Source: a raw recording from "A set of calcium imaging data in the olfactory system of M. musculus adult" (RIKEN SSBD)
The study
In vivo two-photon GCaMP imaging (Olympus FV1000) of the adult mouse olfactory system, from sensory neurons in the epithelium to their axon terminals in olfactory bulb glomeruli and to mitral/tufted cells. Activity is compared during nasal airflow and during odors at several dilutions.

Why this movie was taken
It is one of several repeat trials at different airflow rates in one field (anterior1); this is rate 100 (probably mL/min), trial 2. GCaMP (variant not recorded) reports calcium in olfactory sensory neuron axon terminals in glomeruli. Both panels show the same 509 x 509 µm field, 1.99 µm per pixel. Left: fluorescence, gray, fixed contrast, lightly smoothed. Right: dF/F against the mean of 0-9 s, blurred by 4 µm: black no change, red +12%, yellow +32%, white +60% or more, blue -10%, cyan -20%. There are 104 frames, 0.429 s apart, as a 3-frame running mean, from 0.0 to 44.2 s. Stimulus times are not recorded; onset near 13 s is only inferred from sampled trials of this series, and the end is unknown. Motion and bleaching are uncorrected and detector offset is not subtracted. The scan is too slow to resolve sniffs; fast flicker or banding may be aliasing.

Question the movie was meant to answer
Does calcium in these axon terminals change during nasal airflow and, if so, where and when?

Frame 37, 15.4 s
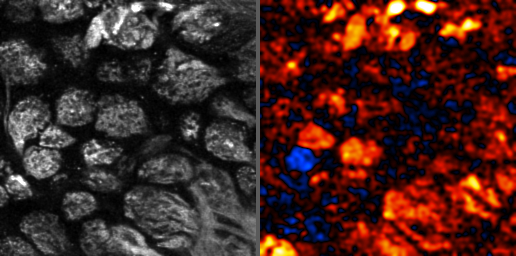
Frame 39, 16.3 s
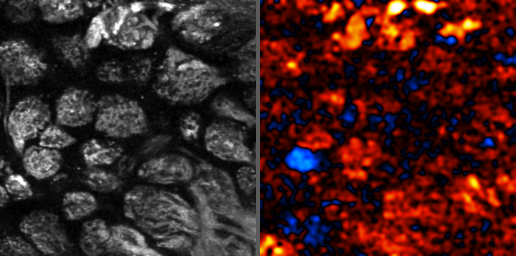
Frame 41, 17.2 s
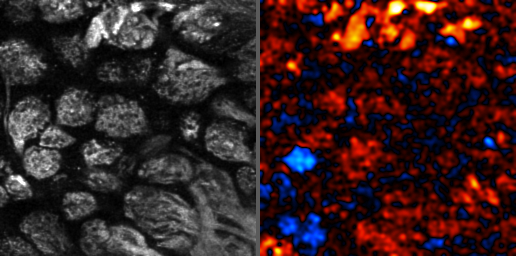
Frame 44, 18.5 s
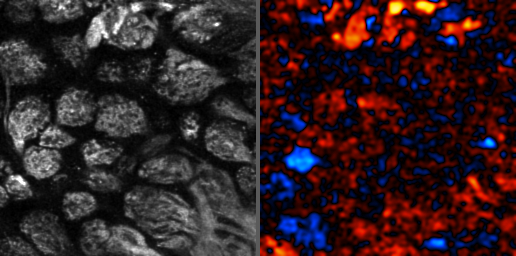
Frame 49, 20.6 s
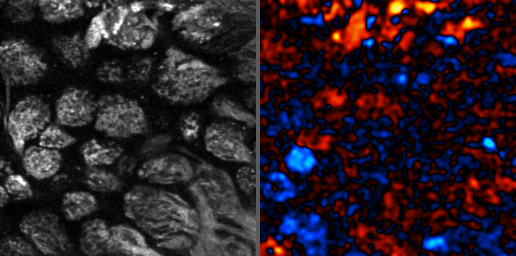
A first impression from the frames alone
One input channel is silenced with no visible excitation first, about 1.5 s after its neighbours are excited. Seen: terminals in this glomerulus are near baseline at 13.7-14.2 s, fall by 15.0 s, fill their outline by 16.3 s (about -14%), deepen slowly to about -18%, and recover after about 24.5 s. Established: presynaptic inhibition of sensory terminals exists and is reported to be largely intraglomerular, and receptors can have basal activity. Inference: with no burst of its own, intraglomerular feedback explains this poorly. The terminals more likely lose spontaneous or sniff-driven firing, through mechanical or adaptive suppression in the nose, washout of ambient odour, or altered sniffing. Lateral inhibition remains possible. The delay and slow deepening may partly reflect calcium clearance and GCaMP decay.

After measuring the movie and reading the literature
Airflow lowers calcium in one smell-input channel
In six of six recordings from one field of a mouse's smell centre, air flowing through the nose dimmed one sensory input site, 1 of 33 measured, with no clear brightening first; why it dims was not tested.

The cause of this event is untested: it would need epithelial imaging, sniff traces, filtered air and GABA-B/D2 block, none available. What is seen is that one olfactory glomerulus dims during nasal airflow, in 6 of 6 recordings of a single field, and that of 33 segmented regions it alone falls by 5% or more in all six.

In the main movie it falls through 14.6-16.7 s, holds near -15% over its outline (-20% in its core), and recovers between about 25 and 30 s. Core falls are -17 to -21% at rates 50 and 100 and reach -47% in the single 300 trial. Loss is greatest in the interior and fades at the rim. Drift is at most 0.2 px, and texture is preserved at 50 and 100 (r at least 0.945), though not at 300 (r 0.69).

Two parts of the claim weaken on measurement. The delay does not repeat: fitted onset relative to the adjacent responder is +1.30 s here, but +0.10, +0.15, +0.55, -0.35 and -0.30 s elsewhere. And 'silenced' is too strong, since the same terminals fall more than twice as far at 300. 'No visible excitation first' stands, with limits. In the main movie there is a +5 to +6% bump around 13 s, but it begins before onset and is mostly shared by quiet glomeruli. Simulation shows the 3-frame running mean would hide a one-frame burst of about +10%. The averaging can therefore hide a brief burst and smear onset, but it could not create a fall lasting ten seconds.

Visible lateral excitation is a poor match in time: at 50 it has ended by 20-23 s while the dip is -18%, and at 100 it has dropped to +4-10%. Only 1 of 7 other non-responding regions equally near a responder also falls at 100. Against this, the dip is deepest at 300, where neighbours are most excited, so lateral inhibition stays alive. A late return at 50 (39 s) and incomplete returns in some trials also fit no explanation cleanly.

The best account, inferred, is that these neurons are active at rest and airflow reduces that activity in the nose. Mechanical suppression, adaptation, altered breathing and ambient-odour washout are not separable.

The nearest paper opened, PMC13116878, describes basal glomerular activity, part airflow-driven, that permits graded decreases to odours. What is left as new is a single airflow-suppressed input glomerulus. The record has no paper text, and the likely source, Iwata et al. 2017, could not be opened; its figure may already show this.

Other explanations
1. Interglomerular presynaptic inhibition (about 25%).
For: deepest at 300, where the mean of the excited glomeruli is +85% at peak and still +61% at 20-23 s; interior location, where terminals lie; late recovery after the excitation ends at 300.
Against: the dip outlasts excitation at 100 and 50. Of 7 other non-responding regions as near to a responder, only 1 falls by 5% or more at 100. Onset does not consistently follow the neighbour's. Work cited in PMC7335155 found this inhibition largely intraglomerular.
Not excluded: unseen glomeruli, slow inhibition, selective wiring.

2. Intraglomerular feedback (about 8%).
Against: no clear own excitation. The bottom glomerulus (175,243) shows excitation then undershoot at 50/100 (+18 to +26%, then to about -23%), so the method finds that pattern.
Not excluded: a brief burst of about 10% or less.

3. Centrifugal or brain-state change (about 5%).
Against: it is glomerulus-specific and repeats across trials.

4. Optical, motion or haemodynamic artefact, or averaging (about 5%).
Against: drift at most 0.2 px, stable or brighter neighbours, texture kept at 50/100.
For: no reference dye; texture changes at 300.

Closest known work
NEAREST OPENED: PMC13116878 (mouse glomeruli, Twitch-2B). Same: glomeruli have stable basal activity, driven in part by OSN firing and airflow, that allows graded decreases ('Inhibited-glomeruli', for odorants). Differs: nostril block lowers basal calcium, whereas here adding airflow lowers one glomerulus; clean air at 300 mL/min gave no group change. LEFT AS NEW: one glomerulus whose OSN-terminal calcium falls with airflow and no recorded odour, in 6 of 6 recordings.

PMC7335155 (opened): OSN odour-mixture antagonism; states that GABA-B presynaptic inhibition is largely intraglomerular (citing McGann 2005) and cites Inagaki et al. 2020, 'Widespread inhibition, antagonism, and synergy in mouse OSNs in vivo', nearest in phenomenon by title but not opened. Differs: odour, not airflow.

PMC11908152 (opened): mitral/tufted imaging and a model; says decreasing responses can arise from spontaneously active ORNs under interglomerular inhibition (rival 1). OSN terminals not measured.

PMC6597857 (opened): phasic clean-air suppression in tufted and mitral cells. Differs: bulb output cells.

PMC3027679 (opened): nasal flow rate reshapes rat bulb unit activity. Differs: no OSN terminals.

PMC7378796 (opened): OSN sniff-locking; no airflow-suppressed glomerulus in the passages read.

PMC9352350 and PMC7073388, opened: odour-evoked OSN input maps; PMC7073388 sets negative values to zero in its ratio images.

PMC6933389 (opened): no match for inhibition terms.

PMC5676773 (abstract only): Drosophila OSN inhibition by odours.

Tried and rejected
Motion or focus artefact: rejected at 50/100 (drift, texture, centroid); at 300 texture r falls to 0.69, read as interior dimming.
Bleaching: unlikely, as the signal recovers at 100, but recovery at 50 is late (39 s) and some trials end below baseline.
A 1.5 s lag: not repeatable. Fits range from -0.35 to +1.30 s. The earlier fit of the rate-100 mean, 14.09 +/- 0.09 s, used a reference that itself rises at onset and so is biased early.
Early excitation: no clear one. My first statement that the lower half shows no rise in any trial was too strong: it is +5% in the main movie, starting before onset and largely shared by quiet glomeruli.
Averaging: a simulated single-frame burst of +10% is hidden by the 3-frame mean; +20% leaves about +7%.
Bright resting glomeruli fall most: not supported; Spearman -0.09 (p 0.59) at 100, -0.22 (p 0.18) at 300.
Other falling glomeruli: in (18,181) a late fall of -5 to -11% at 50/100 and -17% at 300 with little excitation, but it does not reach -5% in all trials in the count. (176,241) and (39,238) fall in all four 100 trials but rise first; at 300 one is +33% and the other -3%.
The a check maps used a constant only in the denominator, which painted dark gaps blue; ignored.

